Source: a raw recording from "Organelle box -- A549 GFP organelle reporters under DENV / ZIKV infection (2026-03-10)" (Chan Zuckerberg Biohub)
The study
Live A549 human lung adenocarcinoma cells, each well carrying one GFP-tagged organelle marker (NPM1, H2BC21, ACTB, SLC3A2 or G3BP1), were imaged in 3D every 6 h on a spinning-disk confocal under four conditions: two uninfected wells, Dengue virus and Zika virus.

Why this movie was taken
It is one field of many, from uninfected control well B4, for comparison with infected wells C4 (Dengue) and D4 (Zika). It was not chosen for what it shows. Left, grey: GFP-tagged SLC3A2, a plasma membrane marker, as a maximum projection that may not span the cells' whole depth; gamma 0.7, and the brightest parts can saturate. Right: label-free phase of the same field, one plane, reconstructed from brightfield. Scale 0.353 µm per pixel. Only 4 frames, at 0, 6, 12 and 18 h after the first frame, so cells can move, divide or detach unseen between frames. Filming began a few hours after virus was added to the infected wells; the exact delay and dose are not given. There is no correction for bleaching, drift or focus. Fields of one well may overlap.

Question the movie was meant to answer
Without virus, what do the SLC3A2 signal, cell shape and cell coverage look like over 18 h, as a baseline for infected wells?

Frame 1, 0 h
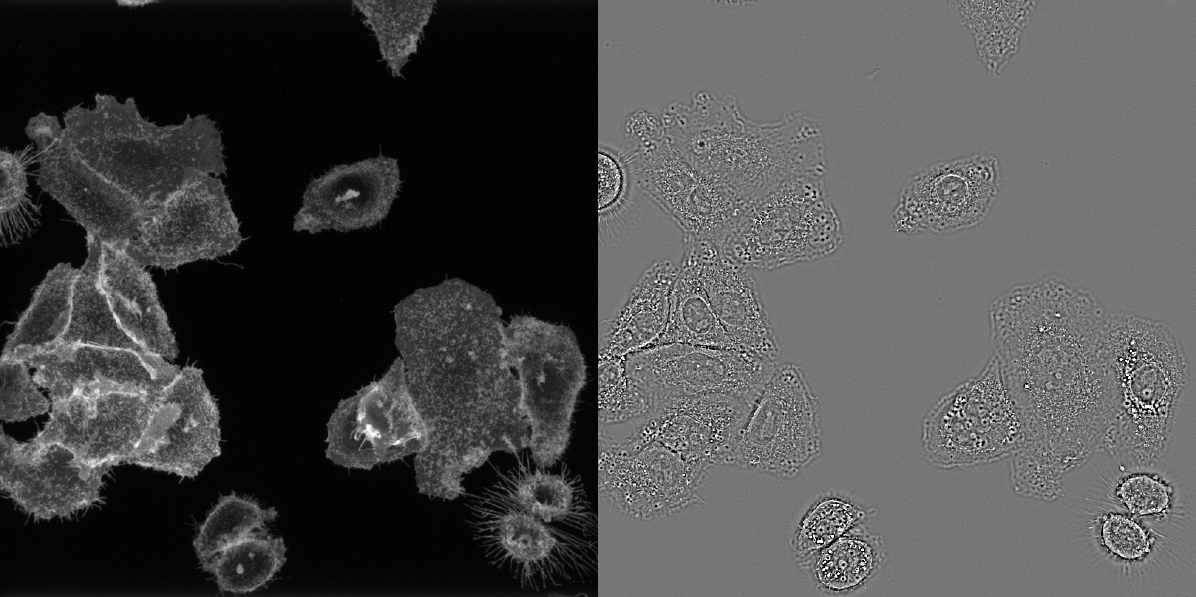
These A549 cells, an epithelial line from a human lung adenocarcinoma, are healthy-looking, well attached and probably proliferating, with about 60% of the field still open substrate. GFP marks SLC3A2 (CD98 heavy chain), a membrane glycoprotein known to pair with light chains such as LAT1 and xCT to bring them to the surface for amino acid exchange; it also associates with integrins, linking nutrient supply to adhesion and growth (PMC10562705). Here SLC3A2 outlines whole cells, including short, microvillus-like surface projections and fine spikes at free edges. It is bright along contacts in the left-hand island, probably because two upright membranes, or thin overlapping ones, crowd into the same optical slice; a maximum projection does not sum depths, but brightness alone still does not show enrichment. A folded patch inside one compact cell of the right-hand cluster is just as bright. Compact bright patches inside several cells, including the isolated one, may be Golgi or endosomal protein in transit, though folded surface membrane is possible.

The cells range from broad, thin and spread to compact. Two adjoining rounded cells at lower right, ringed by long retraction fibres, are probably daughters of a recent division; the rounded cell at the left edge may be in mitosis, but no chromosome marker confirms this.

Without virus, the next 18 h will show how far growth, migration and membrane turnover alone change coverage, shape and SLC3A2, the baseline for judging Dengue and Zika effects.

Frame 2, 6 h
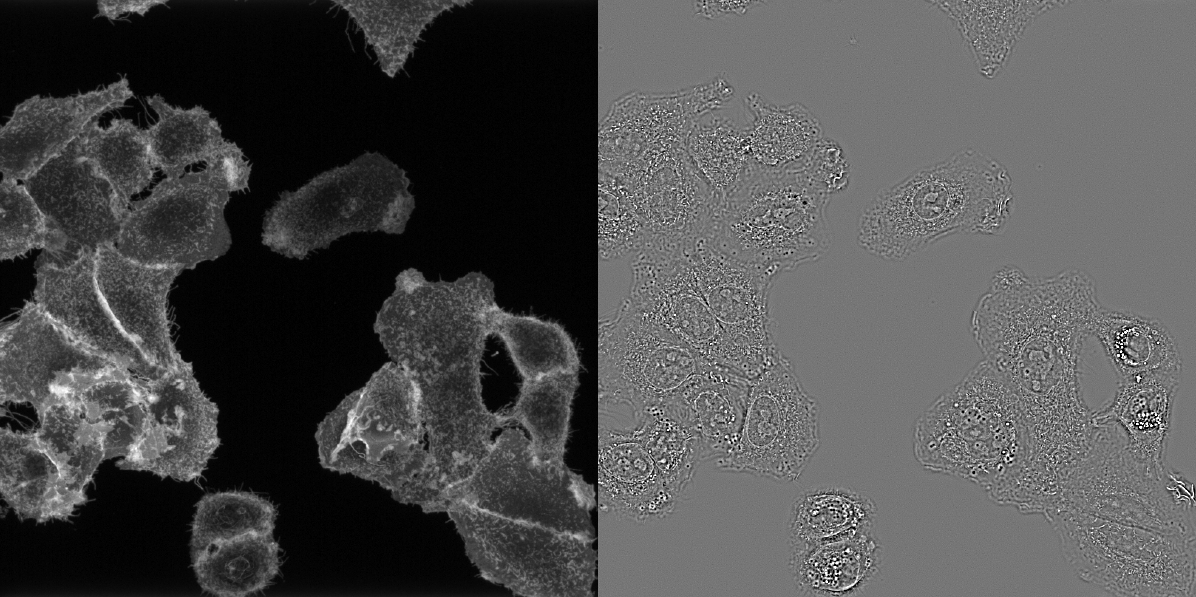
The uninfected cells are probably dividing and respreading, so coverage rises without virus, from about 40 to 47% of the field. The two round cells at lower right are gone, and two broad, flat cells sharing a straight SLC3A2-rich contact lie there and now join the right-hand cluster. This supports the daughter-cell reading: in other epithelial cells, daughters respread along retraction fibres into their mother's footprint (PMC7614879). The rounded cell at the left edge has likewise given way to flat cells, possibly its progeny.

On the right, two small cells joined end to end replace one larger cell. Both carry the refractile granules it held, and an open gap crossed by thin fibres now separates them from the broad cell it had touched, as expected if it rounded up, divided and pulled off its neighbour. Two small neighbours occupy part of the broad upper-left cell's former area, and narrow slits bridged by fibres have likewise opened beside them. Both pairs suggest divisions, which loosen contacts for a while, though 6 h gaps hide the events and migration could contribute.

The isolated cell has spread from about 790 to 1,310 µm² while its mean SLC3A2 signal fell by about a third, so the same membrane protein is probably spread thinner. Its bright central patch has faded to a trace, so that patch was not a fixed store; trafficking, membrane unfolding or a change in sampled depth could explain it. The lower pair stays compact and joined, showing that not every cell spreads.

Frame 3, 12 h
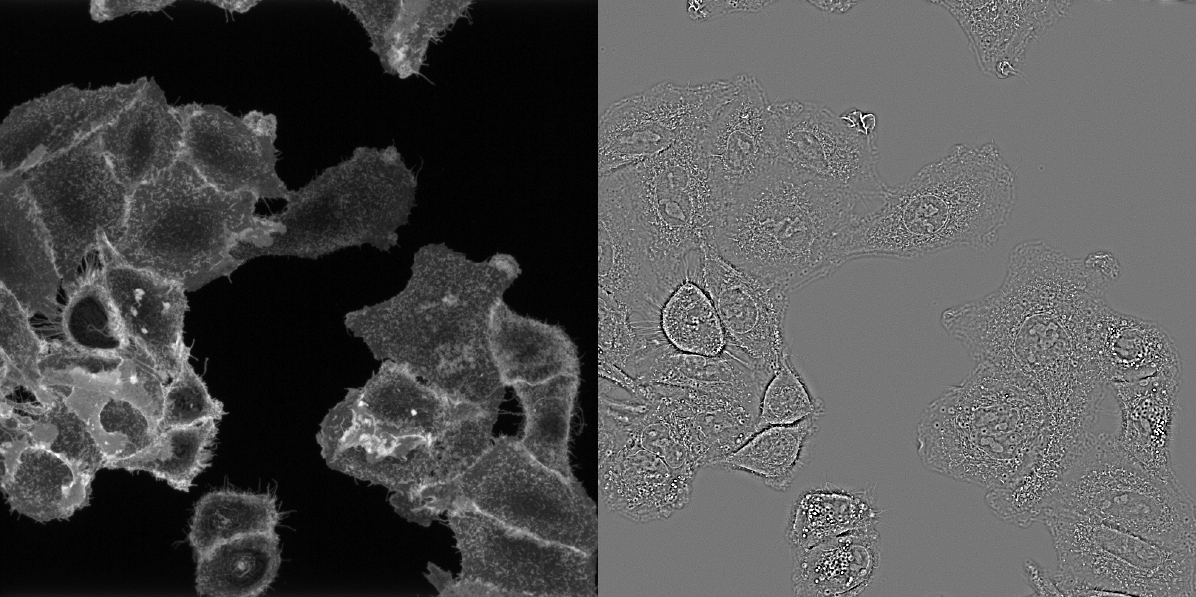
The uninfected cells keep closing up while some round and divide. The formerly isolated cell has joined the left island: its far edge hardly moved, while it and its neighbour extended toward each other. Their lamellae now seem to overlap, which would explain the brighter SLC3A2 patch there, with thin fibres beside it. Within the upper island, the slits between cells have sealed as spread edges met.

Lower down, the long, straight contact has been remodelled. One partner has probably rounded, leaving retraction fibres across ground it vacated, and its edge is now strong in phase. Mitotic rounding is likely, but early detachment is possible. Its dark centre probably means the projection misses its top, not that SLC3A2 was lost.

Two compact cells at the island's edge replace one spread cell, probably new daughters. In the right cluster, the joined small cells have spread and narrowed their gap, while the lower pair stays compact. A virus-free baseline thus includes rounding and local brightness changes.

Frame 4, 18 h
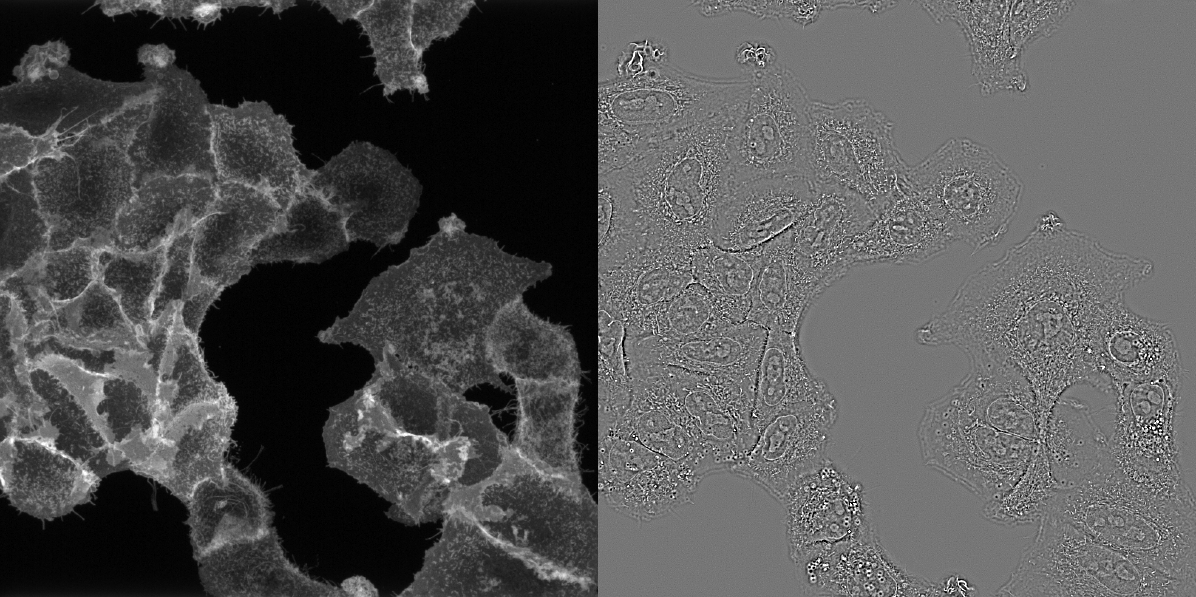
The uninfected island is becoming more crowded as cells probably divide and respread; cells now cover about 62% of the field. The rounded cell is gone, and small flat cells with interphase-looking nuclei pack its site, favouring mitosis over detachment; their membranes cover the ground its retraction fibres crossed. Single nuclei have become neighbouring pairs, each pair split by a new SLC3A2-lined border, in the broad cell above and in the formerly isolated cell, which suggests more divisions. The right cluster's lower-left cell has probably divided too: two nuclei flank a straight, SLC3A2-bright border. Beside them the broad cell has narrowed to a dense arm, and a thin sheet with a smooth edge shows on the arm's far side, apparently continuous with the upper daughter, which would then be crawling under or over it.

The two compact cells at the island's edge have spread. The lower pair has as well, and now touches the island, so its earlier compactness was temporary. Broad, smooth SLC3A2-bright sheets among crowded cells are about two to three times brighter than the cell surface beside them and are probably overlapping lamellae, not raised expression.

SLC3A2-bright patches at the free edges, wrinkled in phase and continuous with thin lamellae, are most likely membrane ruffles, which typically form at leading edges (PMC11507850). Virus-free cells thus gain numbers, contacts and local brightness while keeping SLC3A2 at their surface, but open substrate remains.

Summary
A549 cells grow as an adherent sheet: they round to divide, daughters respread, and advancing edges meet to form contacts. GFP-tagged SLC3A2, a membrane glycoprotein known from other work to support amino acid exchange and integrin signalling, outlines the surface, spikes and borders of these cells. At 0 h, islands and isolated cells lay on open substrate; two adjoining round cells with retraction fibres were probably fresh daughters. By 6 h, two broad cells sharing a straight contact occupied their place, and small cell pairs elsewhere suggested further divisions, with fibre-bridged gaps newly open beside them. By 12 h, the isolated cell had joined the left island, slits within the upper island had sealed, and one cell had rounded on retraction fibres. By 18 h, small flat cells filled that site and newly paired nuclei were separated by SLC3A2-lined borders, also in the right cluster. The compact lower pair had spread and touched the island. Proliferation, spreading and probably migration thus crowded the island, although no division was caught directly.

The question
Partly. Without virus, SLC3A2 remains at the surface in all four frames, and its median level over cell-covered area stays nearly constant (within about 3%). Local signal grows where cells meet or probably overlap, most clearly at 12 and 18 h. Shapes range from broad and flat to compact, and rounding is temporary: the rounded cells at 0 and 12 h have given way to flat cells one frame later. Coverage rises steadily, about 40, 47, 54 and 62% of the field at 0, 6, 12 and 18 h, but gaps remain, and no widespread retraction or loss of cells is visible. Another field of this well and one of the other uninfected well also gained about 23 percentage points, whereas their median SLC3A2 rose by about a fifth, so steadiness of the signal is not general. With few fields, four time points, maximum projections (almost unsaturated here) and no intensity correction, this gives a coverage baseline, not division rates or protein levels.

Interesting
1. Smooth, sharp-edged SLC3A2-bright sheets sit between crowded cells. A small one lies in the left island at 0 h, patches remain at 6 h, and at 12 and 18 h they cover several times more area. At 18 h a thin sheet also shows on both sides of a neighbour's narrowed arm in the right cluster. Neighbours probably extend lamellae over or under one another while their nuclei stay side by side, so contact inhibition may be weak at the edges only. Moderately confident; mixing differently labelled cells and viewing the z-stacks would test it.

2. Some cells hold many round, refractile granules in phase: the lower pair, the right-hand cell at 0 h and both small cells that replace it, and, at first, the right cluster's lower-left cell. These may be lipid droplets, lysosomes or lamellar body-like organelles. In other work, A549 cells build up multilamellar bodies when long culture makes them quiescent (PMC5085087), but here granule-bearing cells probably divided and the lower pair spread with granules still present, so granules do not simply mark cells that have stopped growing. The granules are clear, their identity is not; lipid and lysosome dyes with hourly imaging would help.

3. Wrinkled, SLC3A2-bright patches sit on free edges in every frame, changing place between frames, and similar ones occur in other uninfected fields. They are continuous with thin lamellae, so they are most likely ruffles of actively moving edges, though some shed membrane cannot be excluded. They should not be taken for viral damage. Moderately confident; an actin marker, annexin V and frames every few minutes would settle it.

